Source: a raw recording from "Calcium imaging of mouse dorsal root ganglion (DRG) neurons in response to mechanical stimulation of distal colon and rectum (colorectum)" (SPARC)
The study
Mouse colorectum, spinal nerves and T12 to S1 dorsal root ganglia (DRGs) are kept alive ex vivo, still connected, in 32–34°C Krebs solution. The authors stimulate the colorectum by distension, mucosal shear and chemicals while imaging DRG neurons, to characterise colorectal afferents and map their locations.

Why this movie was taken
One of many recordings surveying ganglia stimulus by stimulus. It shows the L5 DRG of a female mouse (16.7 weeks, saline group); the file name indicates mucosal shear (fluid flow along the lining; 20–30 ml/min in the record). "lyr2" may mean a second focal layer (unsure). VGLUT2 neurons express the calcium sensor GCaMP6f (brighter when calcium rises); widefield. Only a small share of the neurons serve the colon. Top: fluorescence as deposited, reduced in size. Bottom: same field aligned, each spot's rise over baseline relative to its surroundings (black none, white 4%), lightly smoothed; it hides field-wide changes, and movement, focus shifts, debris or dust can light it up. 175 frames, 0–34.8 s, one kept in 12, so brief events may be missed. Stimulus onset and scale are not recorded.

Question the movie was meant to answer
Do any neurons in this ganglion change calcium during mucosal shear, and if so which, when and for how long?

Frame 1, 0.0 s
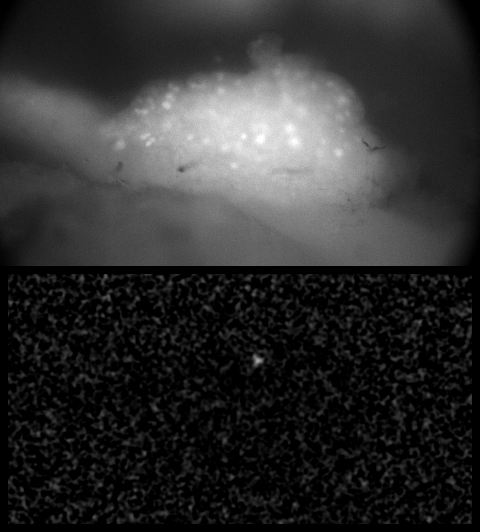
The L5 ganglion holds the cell bodies of sensory neurons, each sending one axon branch to peripheral tissue and another to the spinal cord. Here it swells from a paler nerve or root trunk that leaves one end, and the VGLUT2 neurons carry GCaMP6f, so their somata stand out as scattered bright discs over a haze from out-of-focus cells and axons. Resting brightness mostly reflects indicator level, depth and basal calcium, so the brightest cells are not necessarily firing.

In colorectal afferents, shear along the mucosa can open mechanically gated channels in the endings. The resulting spikes travel to the ganglion, where those that invade the soma open voltage-gated calcium channels and raise GCaMP fluorescence. Most L5 neurons serve the hindlimb and other somatic targets, so few, if any, should respond.

Nearly the whole ganglion is at baseline now. The exception is one soma-sized spot in its upper central part, below the small knob on its margin, which is already above baseline and does not coincide with a conspicuously bright cell. It is probably a neuron with raised calcium, either spontaneously active or already driven. With stimulus onset unknown, one frame cannot separate these, or exclude a local focus shift.

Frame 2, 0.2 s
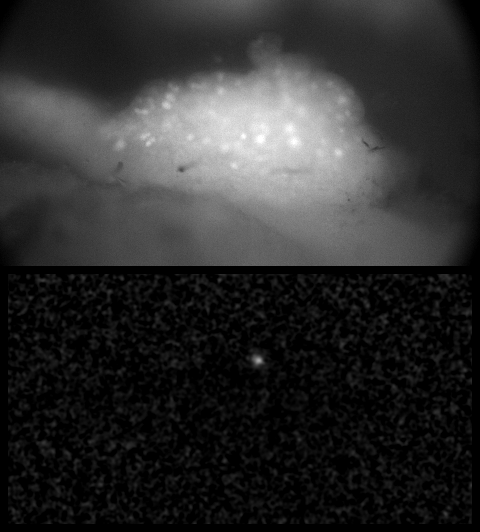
The same single neuron still holds its calcium above baseline, and no other cell has joined it. The soma-sized spot below the marginal knob sits in the same place, slightly rounder and about as strong. That makes a one-frame noise fluctuation unlikely and favours a real cell with raised calcium, although a lasting local focus difference would look similar.

Persistence over 0.2 s does not show that the neuron is still firing. GCaMP6f signals typically take a few tenths of a second or more to decay, and a soma clears calcium slowly through pumps and exchangers, so a burst that ended before the recording could leave this glow. A steady level over the coming seconds would suggest continued spiking, and a smooth decline would suggest recovery.

The rest of the ganglion, including its brightest somata, stays at baseline. The fainter speckle elsewhere reflects lower image noise, not neurons quieting.

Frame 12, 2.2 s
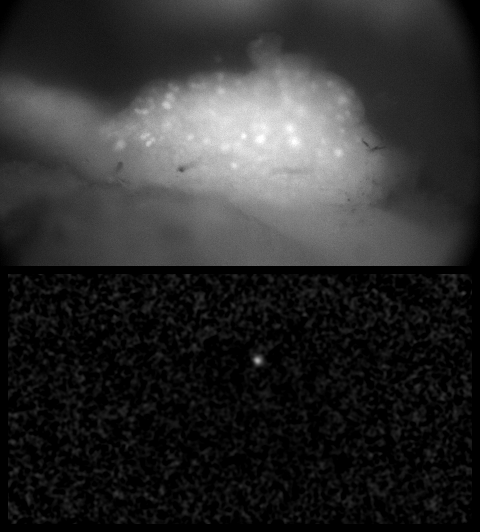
The same neuron has kept its calcium raised for two seconds, and it is still alone. Its soma-sized signal below the marginal knob is present throughout, with no clear decline and no distinct new rises. The small changes in its outline are within noise.

A single spike or short burst just before the recording now looks less likely, because that GCaMP6f signal should have faded noticeably by now. Ongoing firing, with calcium entry roughly balancing extrusion, is probably the simplest explanation. Individual spikes would blur together at this indicator speed and sampling. A strong earlier train could also leave a plateau, since mitochondria in sensory neurons can take up calcium and release it slowly. A fixed focus difference would look just as steady.

No other neuron shows a clear local response, so there is no sign yet of shear recruiting a group of afferents. This cell's activity cannot be tied to shear without a visible onset.

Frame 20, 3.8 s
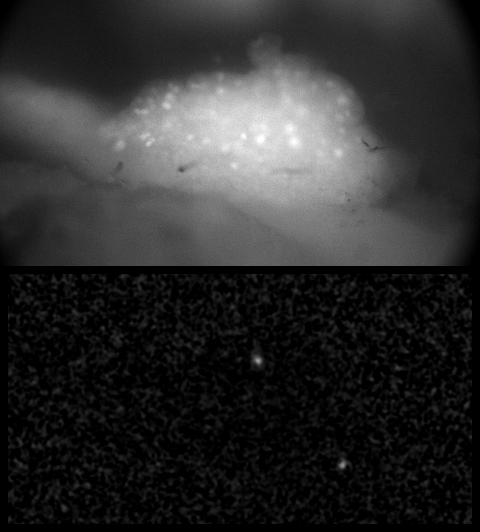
The first neuron still holds its calcium raised, now for nearly four seconds and without a clear decline, which keeps ongoing firing plausible but does not prove it. A second local rise has now appeared near the lower margin, toward the end away from the nerve trunk. It is faint at 3.2 s, clear by 3.6 s and slightly stronger at 3.8 s.

A neuron starting a spike train could produce such a ramp, as each spike adds calcium faster than the soma can extrude it. No distinct soma stands out there at rest, and small dark specks lie on the surface nearby, so a speck sliding off the tissue is the main rival. The specks stay in place, however, and the signal is a rounded, soma-sized brightening with no matching darkening beside it. It is therefore probably a cell whose resting indicator signal is lost in the haze. Whether spikes drive the rise cannot be read from this alone.

No other neuron has joined in, so there is still no sign of afferents recruited together by shear.

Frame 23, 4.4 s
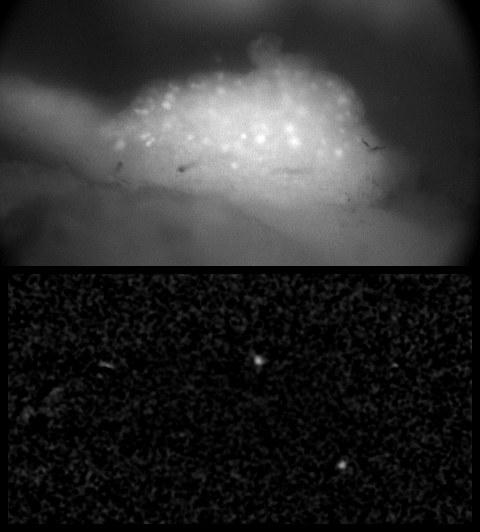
The upper-central neuron still holds its calcium above baseline at 4.4 s, about as strongly as before, so it has neither recovered nor clearly been driven harder. Continued firing remains plausible, though a slow plateau or a fixed focus offset would look the same.

The cell at the lower margin has also held, slightly stronger than at 3.8 s. A neuron still firing, with each spike topping up its calcium, could sustain it. The neighbouring specks remain in place, so a displaced speck is still the weaker explanation.

The nerve trunk shifts slightly against the ganglion. A thin streak at the notch where they join and broad faint patches along the trunk's lower side appear weakly at 4.2 s and strengthen by 4.4 s. Axons can carry calcium signals, but these edge-like shapes fit movement better than firing somata. The lower-margin rise began more than a second before this shift, so the movement did not cause it. Flow through the attached colorectum could tug the nerve, though that is a guess and does not mark shear onset. No additional neuron has clearly responded.

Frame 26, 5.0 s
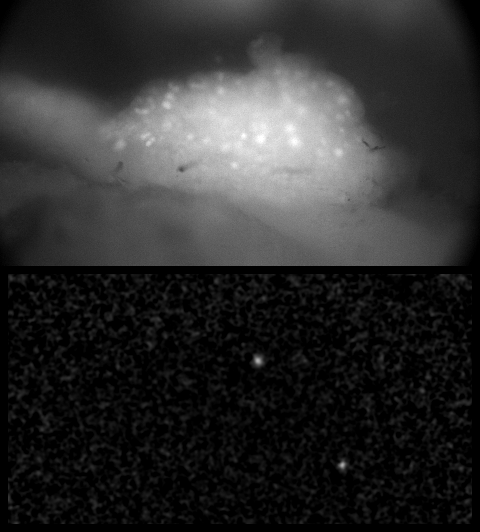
The nerve trunk has settled back against the ganglion after a brief excursion. The broad patches along the trunk are gone by 4.6 s, and the streak at the notch weakens then and disappears by 4.8 s. Axonal calcium would be expected to decay more gradually and along the fibres, so this quick return of edge-like signals fits a small tug and elastic recoil. A pulse in the perfusion or a movement of the attached gut could cause it, but neither can be identified here.

The upper-central neuron keeps its calcium raised through the recoil, at about the same level. Its signal therefore does not follow the trunk's movement, though a fixed focus offset still cannot be excluded. The lower-margin cell also carries on through the recoil, peaking near 4.8 s, so its calcium signal does not follow the movement either. No further soma has responded, and there is still no sign of group recruitment by shear.

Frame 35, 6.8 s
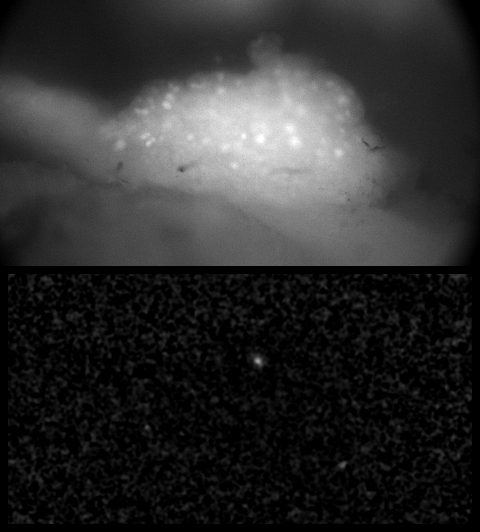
The upper-central neuron still holds its calcium raised, now for nearly seven seconds, but its level has slipped to roughly five-sixths of that in the first two seconds. Spiking that has become slightly sparser would explain this, with extrusion just outpacing entry, but slow mitochondrial release or a slow focus drift remains possible.

The lower-margin cell has begun to recover. It rose over about two seconds, peaked near 4.8 s, and has fallen steadily to about half its peak by 6.8 s. A neuron that fired a train and is now clearing its calcium would behave this way. The rise and fall are both slower than a single GCaMP6f transient, so many spikes, or a slow calcium source, would be needed. The nearby specks have not moved with it, which supports a cell.

A faint point near the cell pair toward the trunk end emerges from the noise only around 6.4 to 6.8 s and cannot yet be called a response. Nothing shows several neurons being recruited together.

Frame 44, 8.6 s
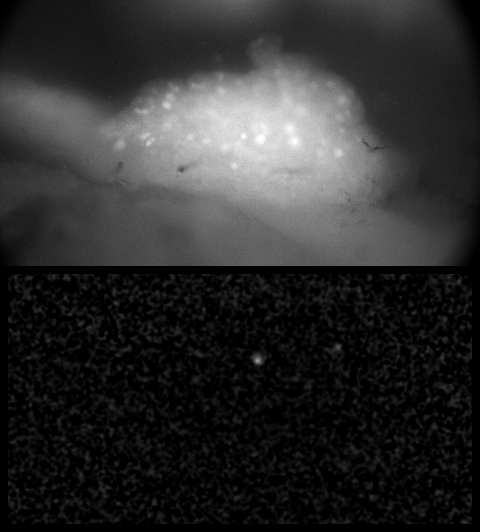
The upper-central neuron still keeps its calcium raised at 8.6 s, but it continues to slip, to about four-fifths of its opening level. That is the start of a very slow recovery, through sparser firing or emptying stores, unless focus is drifting there.

The lower-margin cell has almost completed its fall: after a small rebound near 7.2 s it is faint at 8.0 s and only a trace by 8.6 s. A neuron that stopped firing and pumped its calcium out would produce this gradual return.

The faint point near the cell pair stayed above the noise from 6.4 to about 8.2 s and then vanished. Its persistence at one fixed place makes random noise unlikely and suggests a weakly active cell.

At 8.6 s a new faint spot appears near the upper margin, toward the end away from the trunk, where several somata lie. It rises within about 0.2 s, which is as fast as a spike-evoked transient, so it may be a neuron beginning to fire, but one event cannot establish that. These scattered, separately timed signals do not suggest a common drive from shear.

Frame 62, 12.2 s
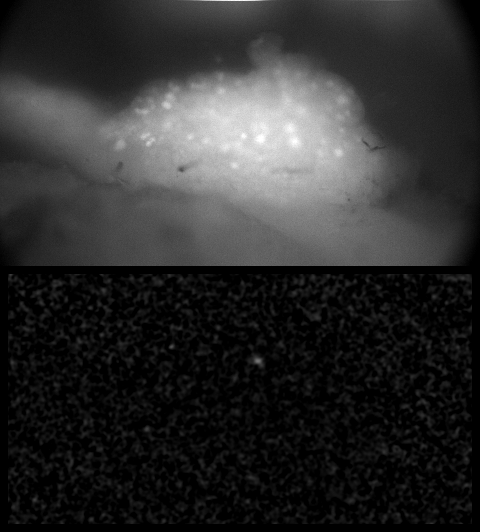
Calcium is now raised at four separate points in the ganglion at once, around 10.4 to 11.8 s. The upper-central neuron's long elevation keeps sinking, to roughly two-thirds of its opening level by 12.2 s, as expected if extrusion is slowly outpacing entry.

The spot at the far upper margin has recurred in exactly the same place: lost by 9.2 s, faint at 10.4 s, strong at 11.0 s, fading at 11.6 s and gone by 12.2 s. Its rise takes a fraction of a second and it falls by half in about 0.4 s, as a few spikes followed by GCaMP6f decay would. The tissue edge stays still and no darkening accompanies the flash, so a neuron is much likelier than a shifting edge. The same site also flashes in distension and shear recordings of this ganglion, so its firing is not specific to this stimulus.

A central cell just trunkward of the persistent neuron rises more slowly, from about 8.8 s, peaks near 10.4 to 11.4 s and is weak by 12.2 s. Its soft outline suggests a deeper soma. The point below the cell pair also rises, from 10.0 to 12.4 s, clearly above the noise.

These overlapping events could include shear-driven afferents or spontaneous firing. Their different starting times and speeds give no sign of one common trigger.

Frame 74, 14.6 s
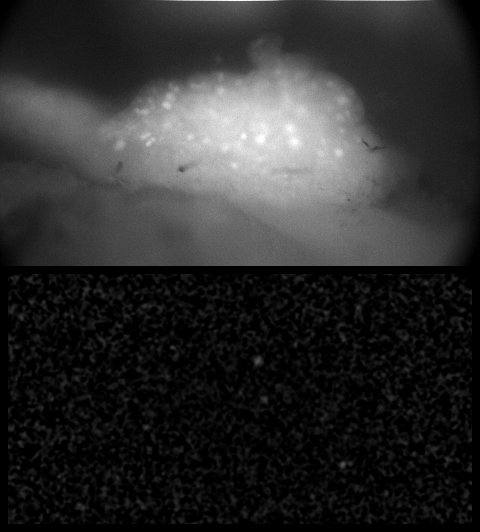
The persistent upper-central neuron is clearing its calcium slowly: its signal at 14.6 s is about half its opening level, extending the earlier decline. That fits sparser firing or emptying mitochondrial stores better than a strictly fixed focus offset, though drifting focus could also weaken it. The central cell just trunkward of it also fades to near baseline.

A brief event at the trunk-side upper margin, close to a cluster of somata, is faint at 12.2 s, peaks at 12.6 s and fades by about 13.8 s. A short burst followed by GCaMP6f decay would fit. The spot is smaller than most somata, but it brightens with no paired darkening and does not follow tissue movement, so a small or partly hidden cell is likelier than a shifting edge.

From 13.8 s a faint rise persists beside the brightest central soma. That neuron may be starting to fire, although the change is no larger than slight movement of so bright a cell would produce.

The lower-margin cell becomes active again, with a short rise at 13.0 to 13.6 s and a second starting by 14.4 s, in the same place as before. Recurrence at one point supports intermittent firing.

These separate, staggered changes show no group recruitment by shear.

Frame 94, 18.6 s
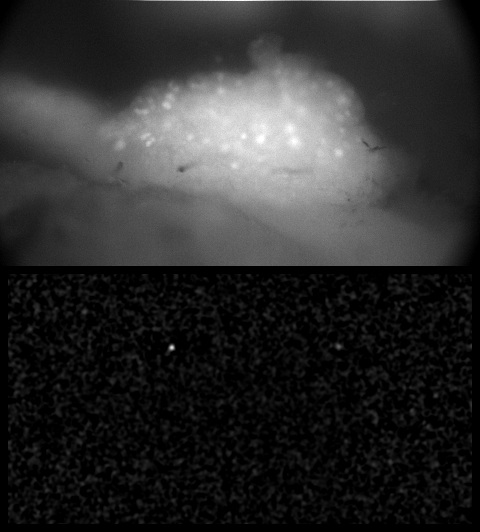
The long-active upper-central neuron has all but returned to baseline: its signal thins from 15.2 s and is near the noise by about 17.2 s. This gradual fall fits firing that stopped or sparse spiking outpaced by extrusion, and further weakens a fixed focus offset. The rise beside the brightest central soma also faded without developing.

A neuron at the trunk-side upper margin is probably firing repeatedly, because a signal absent at 16.6 s rises steeply from 17.0 s, dips at 17.8 s and climbs higher by 18.6 s, as two closely spaced bursts would make it do. It lies beside the soma cluster where the 12.6 s burst was seen. The steep, localised recurrence favours a cell over a shifting edge.

The point below the cell pair builds from about 14.4 s, peaks clearly at 17.2 s and is gone by 18.0 s, probably a small cell whose activity ends abruptly. The lower-margin cell peaks around 15.2 to 16.0 s and clears by about 17.4 s, a shorter repeat of its first episode. A faint signal at the far upper-margin site returns at 18.4 to 18.6 s.

Activity is passing between scattered sites, not building together, so shear remains unproven as its cause.

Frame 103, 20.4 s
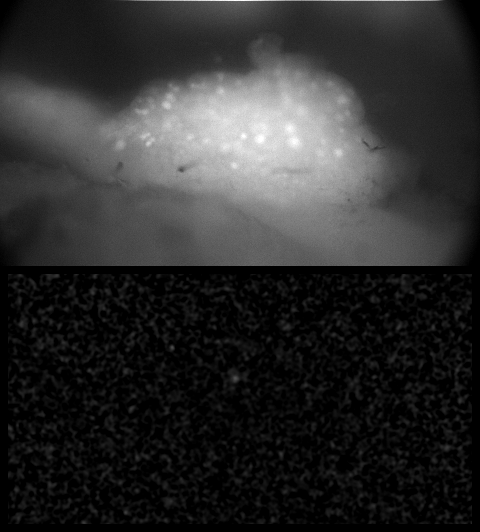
The neuron at the trunk-side upper margin is probably recovering after its burst. Its signal stays strong to about 19.2 s, then drops quickly by 19.6 s and is almost lost by 20.4 s. A fall over roughly a second fits spiking that stopped, followed by calcium extrusion and GCaMP6f decay. The smooth decay in place supports a cell, though the signal remains smaller than most somata.

The far upper-margin site, which flashed weakly at 18.4 to 18.8 s, peaks at 19.4 to 19.6 s and is near noise by 20.2 s. These are two more brief transients at the site that flashed near 8.6 and 11 s, consistent with one neuron firing a few spikes at a time.

The central cell that rose near 10 s is active again. Its broad, soft signal, trunkward of the brightest somata, steps up at about 19.0 s and is clearest at 20.4 s. Its blur suggests a deeper, out-of-focus neuron, and its return to the same place makes noise unlikely. One site is rising while the others fall, so a shared shear drive remains unsupported.

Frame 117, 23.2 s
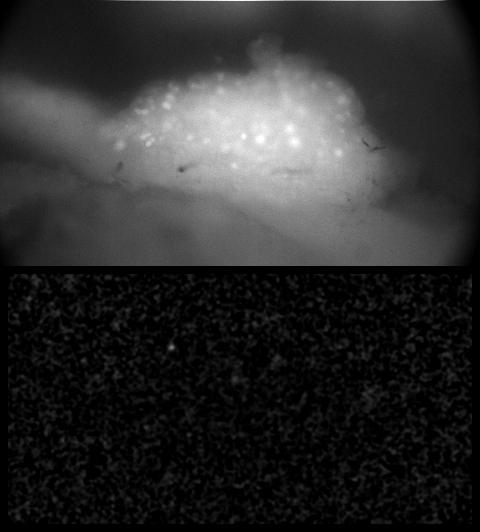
The neuron at the trunk-side upper margin has probably fired again, its third main episode after those near 12.6 s and 17.2 to 19.2 s. Its signal sinks into the noise by about 21.0 s, returns faintly at 21.8 s, peaks at 22.6 to 22.8 s and is already weaker at 23.2 s. A fast rise with a fall beginning within half a second fits a short burst of calcium entry followed by extrusion. Repetition at one fixed point, out of step with tissue movement, favours an intermittently firing cell over a rocking edge.

The central cell peaked near 20.6 s and then eased, but it stays slightly above baseline and strengthens again at 23.0 to 23.2 s, as low-rate firing in a deep, blurred soma might appear. A separate, very faint rise lies just beyond the upper-central neuron, on the side away from the trunk, from about 20.8 s. It is too weak to call a response. A broad, faint patch at the end away from the trunk, from about 21.8 s, lies near the dark fibre and is more likely movement than firing.

One site bursting repeatedly while another simmers looks as much like spontaneous activity as a shear response.

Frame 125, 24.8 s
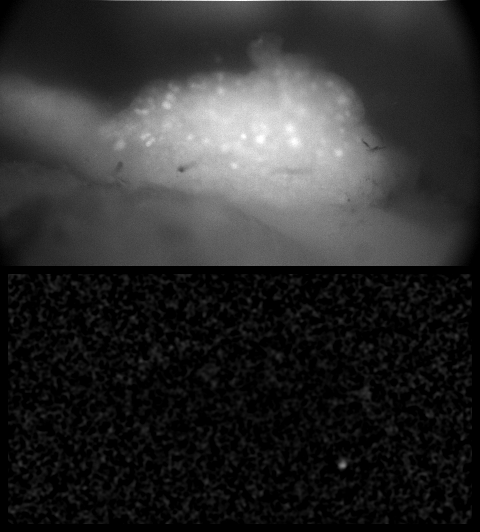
The lower-margin cell has become active for a third main time, which makes an intermittently firing neuron there more credible. Its signal is faint at 23.8 s, clear by 24.0 to 24.2 s and still strong at 24.8 s, in the same place as its earlier rises near 3.2 and 14.6 s. Calcium entry during a renewed spike train would fit this climb and hold. The roughly 10 s spacing could reflect slow bursting. The neighbouring specks have not moved enough to produce a rise this large, and the same site also brightens in a distension recording of this ganglion, so a moving speck is unlikely.

The neuron at the trunk-side upper margin ends its third episode with a sharp fall by 23.8 s, a small second rise at 24.2 s and only a trace by 24.8 s, as a stray spike or two would add. The far upper-margin site flashes at 23.2 to 23.8 s, as abruptly and briefly as its earlier events, so this is probably another short firing episode. The point below the cell pair rises from 23.0 to 24.2 s, and the central cell stays slightly raised until about 24.4 s.

Several sites overlap here, but each starts at its own time, so common drive by shear remains unsupported.

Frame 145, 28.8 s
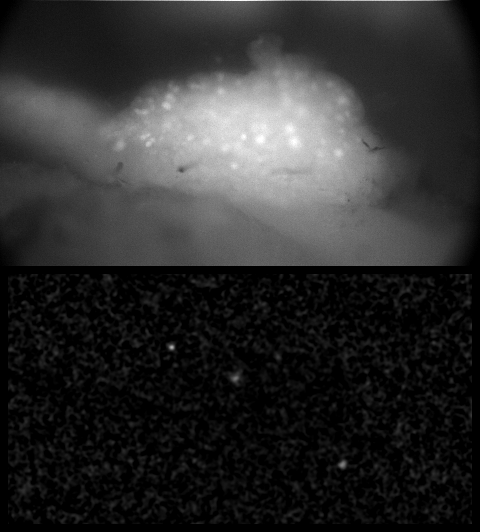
Several cells are active together in this stretch, more than at the similar overlap near 11 s. The rises still start at different times, which fits independent bursting at least as well as a shared shear drive.

The neuron at the trunk-side upper margin enters a fourth main episode: low at 26.8 s after a small rise at 25.6 s, strong at 27.4 s, dimmer at 28.2 s and brighter again at 28.8 s, as two closely spaced bursts could produce. The point below the cell pair climbs from 25.4 s and also peaks at 27.4 s, where a small round soma briefly shows up against the haze. It falls by half in about 0.6 s and is gone by 28.4 s, as GCaMP6f would after spiking stops. The shared peak time is notable, but that cell had already been rising for two seconds.

The central cell builds from about 26.8 s and jumps at 28.6 to 28.8 s, its third rise in the same place. A faint site just beyond the upper-central neuron, on the side away from the trunk, is also raised and best seen near 27.4 s. It is a separate place, and the long-active neuron itself stays at baseline. The lower-margin cell has held for almost 5 s, consistent with sustained firing.

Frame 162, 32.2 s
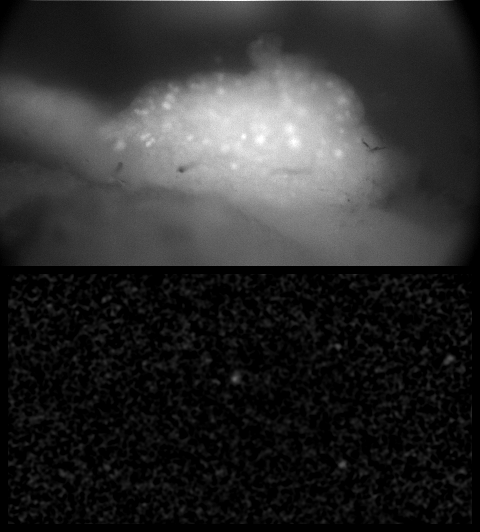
The central cell has now kept its calcium raised for about 5 s, longer than its rises near 10 and 20 s. The signal stays in place from 28.8 to 32.2 s, peaking near 31 s and softening only slightly at the end. Calcium entry from continued spiking, roughly balanced by extrusion, is probably the simplest explanation, and the recurrence strengthens the case for a deeper, blurred cell.

The neuron at the trunk-side upper margin ends its fourth episode, dropping by 29.4 s, lingering at a low level and reaching the noise by about 31.0 s, the fast-then-slow fall expected once spiking stops. The lower-margin cell weakens gradually, most visibly from about 31.6 s, consistent with slow clearance. The far upper-margin site fires again, with two brief transients peaking at 30.8 and 32.0 s. The faint site beyond the upper-central neuron fades, with little left after about 30.6 s.

A spot off the ganglion, in the bath, drifts steadily and is probably floating debris. Its motion contrasts with the active sites on the ganglion, which brighten and dim without moving. With one site sustained while others fall, the overlap near 27.4 to 28.8 s did not grow into group recruitment by shear.

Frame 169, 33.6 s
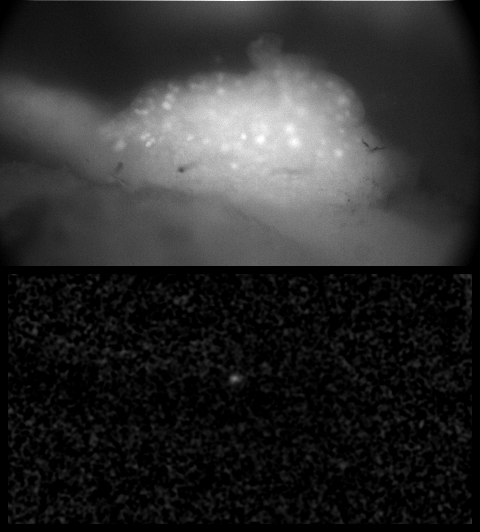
The central cell now has the most strongly raised calcium, about 6 to 7 s after its rise began. Its signal stays in place and is slightly more compact and bright from 33.2 to 33.6 s, so the softening at 32.2 s was not the start of recovery. Continued spiking that replaces the calcium being extruded is probably the simplest explanation. Slow mitochondrial release after an earlier train, or a small lasting focus change, could also hold it up. A dip in light across the whole field at 33.6 s, bath included, is not a calcium change.

The lower-margin cell is still finishing its longest episode, at less than half its peak and declining slowly through 33.6 s. A neuron that has stopped or slowed its firing would clear its calcium this way. The far upper-margin site's latest transient is over by about 32.4 s, and the bath spot also disappears.

With the other sites falling or quiet and no new cell joining, one neuron's sustained activity does not show a group response to shear. Without an onset time, it cannot be called shear-driven or spontaneous.

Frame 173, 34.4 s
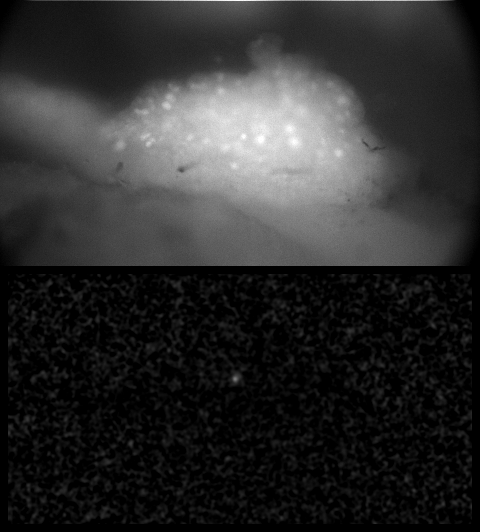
The central neuron still holds its calcium above baseline, about 7 s after the rise began, but it may be starting to recover. Its signal stays strong to 34.0 s, then is slightly smaller and dimmer at 34.2 and 34.4 s, without changing place. Sparser spiking, with extrusion beginning to outpace entry, would fit. The drop is small, though, and this signal softened near 32 s and then recovered, so two frames do not establish a decline.

No other neuron has joined it. The lower-margin cell completes its slow recovery, sinking into the noise by about 34.4 s, and the other sites active earlier remain quiet. The ganglion is therefore close to the state in which the movie opened, with one cell raised and the rest at baseline, but it is a different cell. That turnover fits a few neurons firing in independent episodes better than a population held active by a shared input. A few shear-sensitive colonic afferents could still be among them, but without an onset time this movie cannot identify them.

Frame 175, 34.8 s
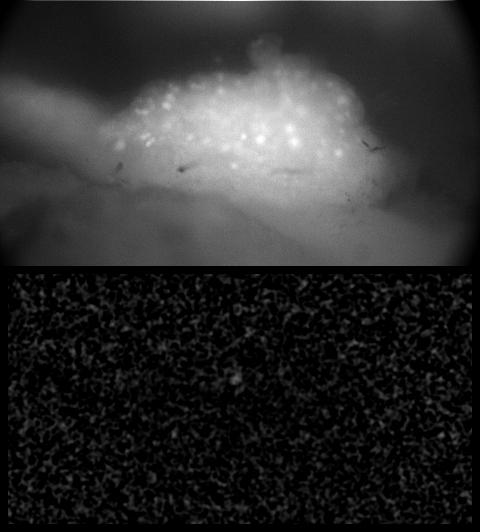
The central neuron still has raised calcium as the recording ends, more than 7 s after its rise began, so its recovery is not captured. Its signal is nearly unchanged at 34.6 s, then looks dimmer and more ragged at 34.8 s. Extrusion overtaking a weakening calcium entry would fit, but speckle rises across the whole field in that last frame, bath included, so the drop may be noise and the speckle is not new firing.

No other neuron joins in. Over the movie, six sites change well above the noise without moving: the upper-central neuron, near baseline by about 17 s; this central cell, active near 10 s, from 19 to 24 s and from about 27 s; the lower-margin cell in three main episodes; the trunk-side upper-margin cell in repeated bursts; the far upper-margin neuron in brief flashes; and the cell below the pair. The two upper-margin sites have the steepest rises and so look most like spike-evoked transients. Most of the ganglion stayed at baseline, as expected if few L5 neurons serve the colon, but without an onset time none of these cells can be assigned to shear over spontaneous firing.

